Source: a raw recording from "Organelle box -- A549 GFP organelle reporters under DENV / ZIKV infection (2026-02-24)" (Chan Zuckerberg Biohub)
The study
Live A549 human lung adenocarcinoma cells, each well carrying one GFP-tagged organelle marker, were imaged in 3D under four conditions: two uninfected wells, Dengue virus and Zika virus. This marker was filmed in 9 Zika fields (well D5), 9 Dengue fields (C5) and 17 uninfected fields (A5, B5).

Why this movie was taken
It is one field of a systematic collection comparing organelles with and without virus, not chosen for what it shows; it may be uneventful. Virus was added to this well (D5), but no channel reports which cells are infected, and the dose is not given. Left: GFP-RAB11A, marking recycling endosomes, as a maximum projection that may not span the cells' whole depth (gamma 0.7, fixed contrast; brightest parts can saturate). Right: label-free phase, one plane, of the same field. Spinning-disk confocal, 0.352 µm per pixel. Only 4 frames, at 0, 6, 12 and 18 h after the first; filming began a few hours after virus addition. Cells can move, divide or detach unseen between frames. Bleaching, drift and focus are uncorrected. Fields of one well may overlap and are not independent replicates.

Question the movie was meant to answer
Do the distribution and brightness of GFP-RAB11A, and the cells' shape, number and attachment, change or stay the same over 18 h in a Zika-treated well, and how does this compare with the uninfected and Dengue wells?

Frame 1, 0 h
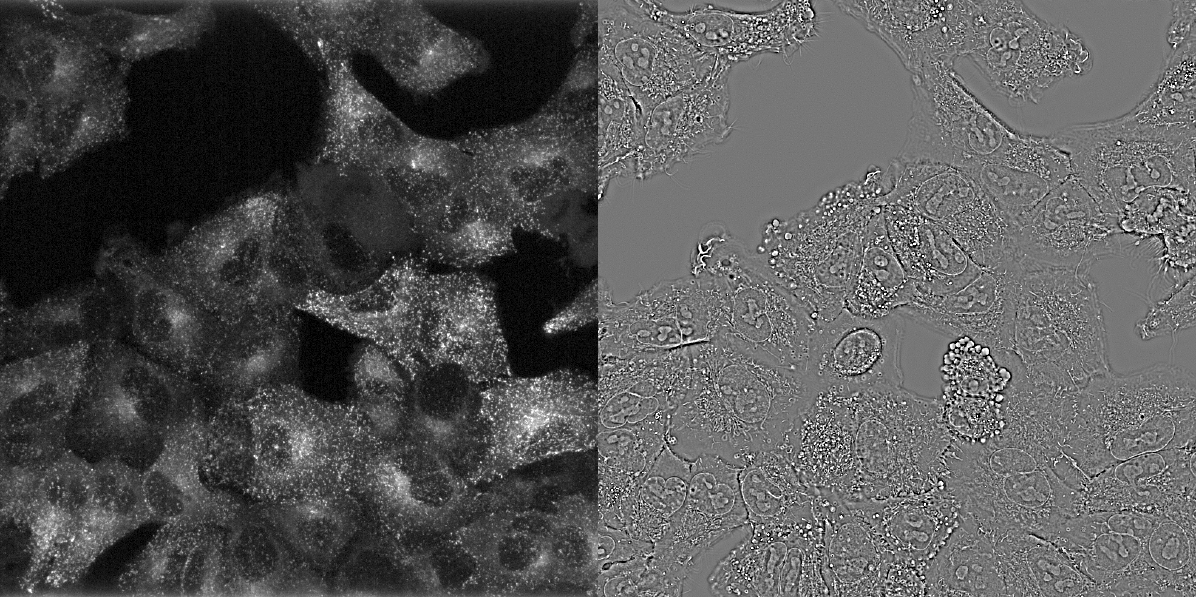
These A549 cells are running their recycling pathway: RAB11A, a small GTPase, sits on recycling endosomes and, when GTP-bound, recruits effectors and motors that return internalised receptors and membrane to the surface. GFP-RAB11A marks many small carriers spread through the cytoplasm, and many cells add a hazier, brighter pool beside the dark nucleus, probably the pericentrosomal recycling compartment where microtubules converge. The cells bordering the central gap instead carry dense puncta almost to their edges. Zika replicates on remodelled ER and leaves by secretion, so the experiment asks whether infection also disturbs this recycling traffic, or the cells' survival and attachment.

At this first time point, a few hours after virus addition, most cells are spread and attached, with clear nuclei and nucleoli in phase, in a patchy layer whose open spaces take up about 18% of the field. Reporter level varies: one large cell is dim and diffuse with few puncta, which may reflect low expression rather than infection. Some cells are blebbing: those along one border of the large gap, one at the right edge, and a contracted, bleb-covered body beside the central gap. That body has two lobes, each with its own RAB11A patch, so it may be two cells, perhaps daughters respreading after division, rather than one dying cell. Another cell nearby is compact and rounded. With no infection marker, none of this can be attributed to Zika; background stress or death and division are alternatives.

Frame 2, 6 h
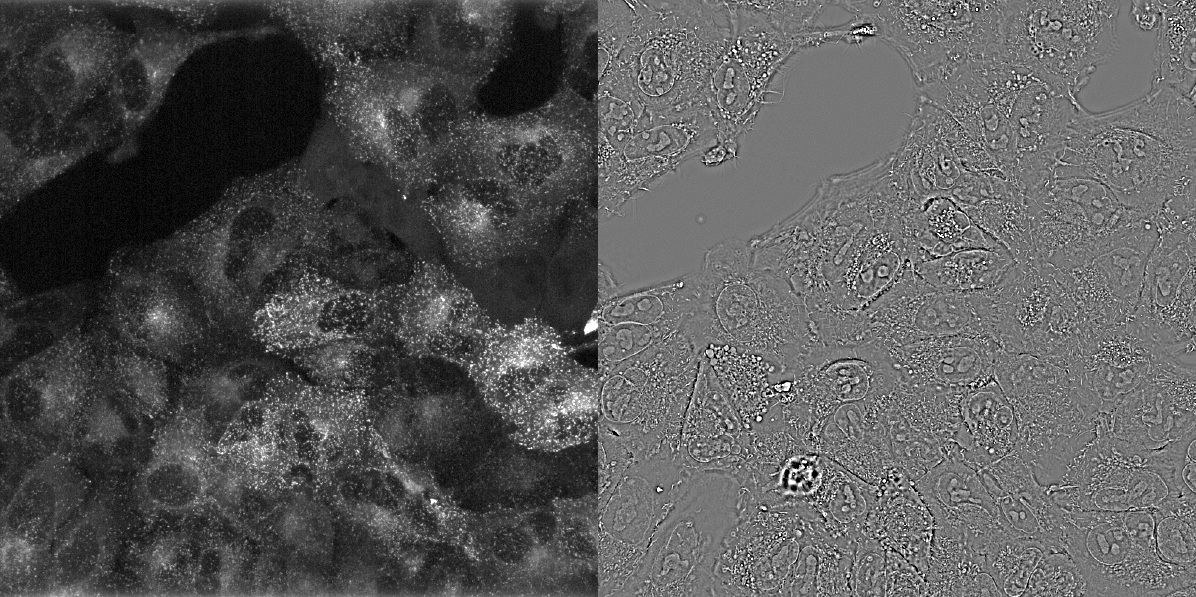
The layer is closing up: by 6 h, open space has fallen from about 18% to 11% of the field, as cells covered the central gap and almost all of the neighbouring gap toward the right, and narrowed the two upper ones. Spreading and migration into free space probably account for this, perhaps with unseen divisions. Cells bordering the large upper gap, blebbed at 0 h, now present a smooth, thin, lamella-like front, so those bulges were not a sign of imminent loss. Where the two-lobed blebbed body stood there are now two attached cells, one well spread and one compact and granular, which fits respreading of a pair but does not prove it. Stress appears elsewhere: a granular, bleb-edged cell lies below the large gap, where the cells were spread and smooth at 0 h, and a refractile, vacuolated round body, probably a dying or detached cell, sits lower in the layer.

Recycling endosomes keep their general arrangement, with scattered RAB11A puncta and hazy juxtanuclear pools. A few bright cells, now in contact, carry dense puncta, including over the nuclear shadow, probably from above or below it in projection. Dim, diffuse cells persist beside them, which fits uneven reporter expression. Nothing here is attributable to Zika.

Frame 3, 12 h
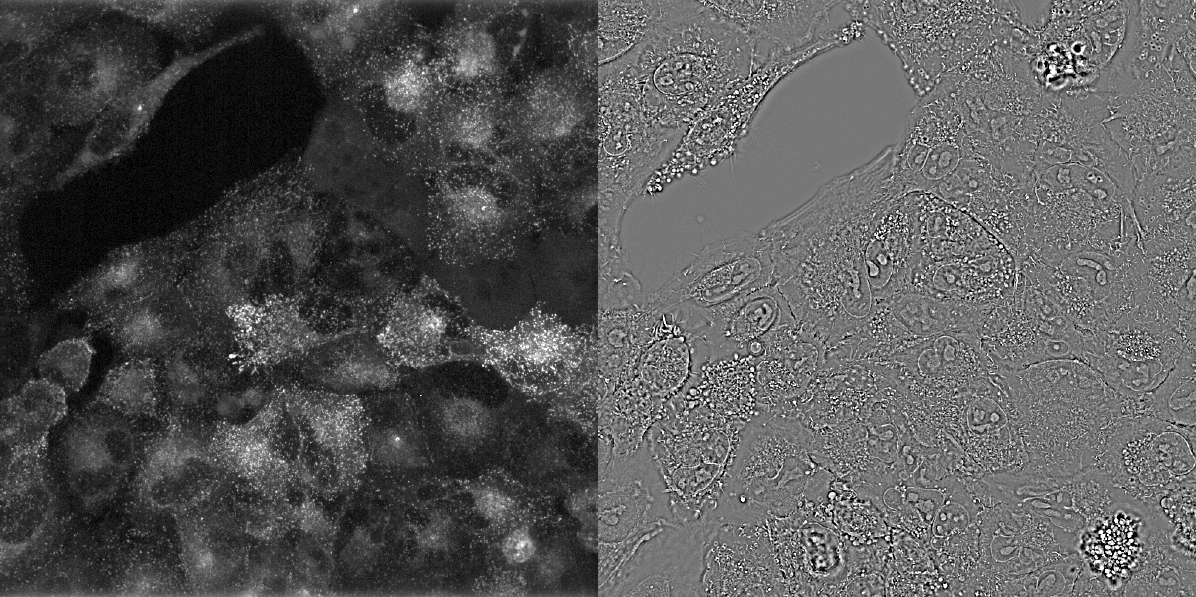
The layer is still filling in, more slowly, while more cells contract or round up. Open space falls from about 11% to 8% of the field: cells have covered nearly all of the upper-right gap and closed the far end of the large one. The cell on that gap's upper border, already drawn out at 6 h, has narrowed into a strip with a beaded, granular margin, suggesting local retraction or stress. Below the gap, two neighbouring cells have contracted, opening dark space beside them; RAB11A signal outlines their edges, perhaps only because a rounded cell puts more membrane in projection. The granular, bleb-edged cell beside them persists. Three refractile bodies now sit on or in the layer: two granular or beaded ones, and a vacuolated one low in the field, which could be the body seen at 6 h after a shift of some 30 µm. Dying or extruded cells are the likeliest reading.

Recycling endosomes remain dispersed puncta. The juxtanuclear RAB11A pools in the upper right stand out about as much from the surrounding cytoplasm as they did at 0 h, so there is no clear gathering toward the centrosome; they are easier to see now that the cells there are packed together. The strongly labelled cells keep dense puncta, and one has clustered bright carriers at a frayed edge. Between two of them, thin labelled strands frame a small dark space that holds a round body in phase. Diffuse neighbours stay diffuse, supporting persistent differences in reporter expression. Zika could contribute to the rounding, but so could background death.

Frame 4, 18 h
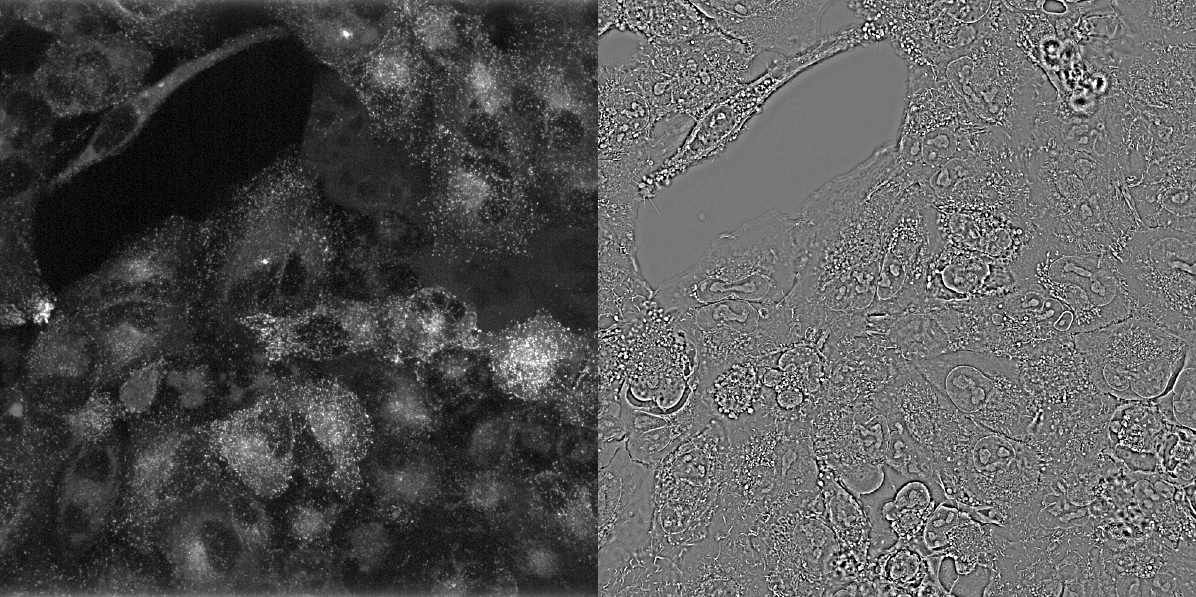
More cells are now contracting, blebbing or rounding within a layer that otherwise remains attached, and its net closure has stalled at about 8% open space. Strongly refractile, granular texture has spread from about 22% to 32% of the cell area. Swollen or lobed cells appear below the large gap and at the right edge, the bleb-edged cell below the gap has shrunk to a compact granular ball, and a cluster low in the layer has rounded up and opened small new spaces. Another small space has opened among the cells behind the gap's upper border. Stress or early death seems likeliest, though some smooth round cells could be dividing. The upper-right refractile body has broken into beads, which fits dying-cell debris, and the granular body low in the layer is gone from its place, so it may have detached. Meanwhile, cells on the gap's lower border keep a thin lamella, and the strip-like cell opposite stays attached, so its narrowing was not imminent loss.

Recycling endosomes remain mostly dispersed RAB11A puncta with juxtanuclear pools, no more concentrated than before. One strongly labelled cell now has rounded dark spaces outlined by RAB11A-positive strands; nucleoli lie beneath them in phase, so they are probably a nucleus, perhaps lobed, crossed by carriers above or below it. A labelled hoop beside it surrounds a smooth round body. Its neighbour's puncta look more elongated and aligned, possibly tubules.

Late Zika damage could contribute, but crowding, background death or imaging stress might too, and a change of focus would also alter the phase texture.

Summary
RAB11A directs recycling endosomes, which return internalised membrane and receptors to the cell surface; in A549 cells, depleting a RAB11 effector, RCP, slows migration (PMC5739595). At 0 h, A549 cells formed a patchy layer with about 18% open space, scattered RAB11A puncta and hazier juxtanuclear pools; some cells were blebbed, including a two-lobed body beside the central gap. By 6 h, open space was about 11%: cells had covered the central gap, probably by spreading and migrating, a thin lamella had replaced a blebbed margin, and two attached cells stood where the two-lobed body had been. At 12 h, filling-in had slowed, a bordering cell had narrowed into a strip, two cells below the gap had contracted and three refractile bodies were present. By 18 h, closure had stalled at about 8% open space, and more cells were rounded, lobed or blebbed, especially low in the layer and at the right edge. Recycling endosomes stayed punctate and dispersed with juxtanuclear pools throughout, without a general collapse or gathering.

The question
Partly answered. RAB11A distribution is broadly stable: juxtanuclear pools are about as distinct at 12 and 18 h as at 0 h. Mean signal over the cells falls about 14% by 18 h, but two uninfected fields fell by about 6% and 16%, so neither bleaching nor ordinary variation can be excluded. Cell shape changes more. Strongly refractile texture rises from about 14% of the cell area at 6 h to 32% at 18 h. It also rises in two other fields of this Zika well (13 to 24% and 15 to 27%) and one Dengue field (12 to 21%), but not in one field from each uninfected well (17 to 15% and 16 to 10%). Rounding and stress therefore look commoner in the virus-treated wells, with Zika highest; focus may contribute, and one well per virus cannot prove the cause. In other work, wild-type A549 layers kept their confluence for six days after low-dose Zika (PMC7349056), so wholesale early loss need not be expected. Most cells here stay attached. Cell number was not counted, and loss or division cannot be followed across six-hour intervals.

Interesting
1. Large, smooth cells beside the gap and at the right have dim, diffuse signal with few puncta. They may express little reporter, show only autofluorescence, or hold RAB11A in the cytosol. The pattern is clear, its cause uncertain. Staining the same cells for GFP and for total RAB11A would separate these.

2. At 18 h, a strongly labelled cell contains dark spaces outlined by RAB11A strands. Nucleoli lie beneath them in phase, so a nucleus crossed by carriers in projection is likelier than vacuoles, although a hoop beside it encloses a separate round body. A neighbour's aligned, elongated puncta could be recycling tubules. Confidence is low to moderate. Inspecting the z-stack, faster imaging and transferrin recycling would test it.

3. A few nuclei look curved or indented at 12 and 18 h, some with a RAB11A pool lying against the hollow. In other work, Zika gathers actin, tubulin and vimentin around the nucleus by 24 h (PMC10766649). But vimentin gathers in the hollows of misshapen nuclei in a breast cancer line too (PMC11647624), and lobed nuclei also occur in an uninfected field here. Confidence is low. Nuclear-shape measurements across all wells, with viral envelope or double-stranded RNA staining, would test the link.

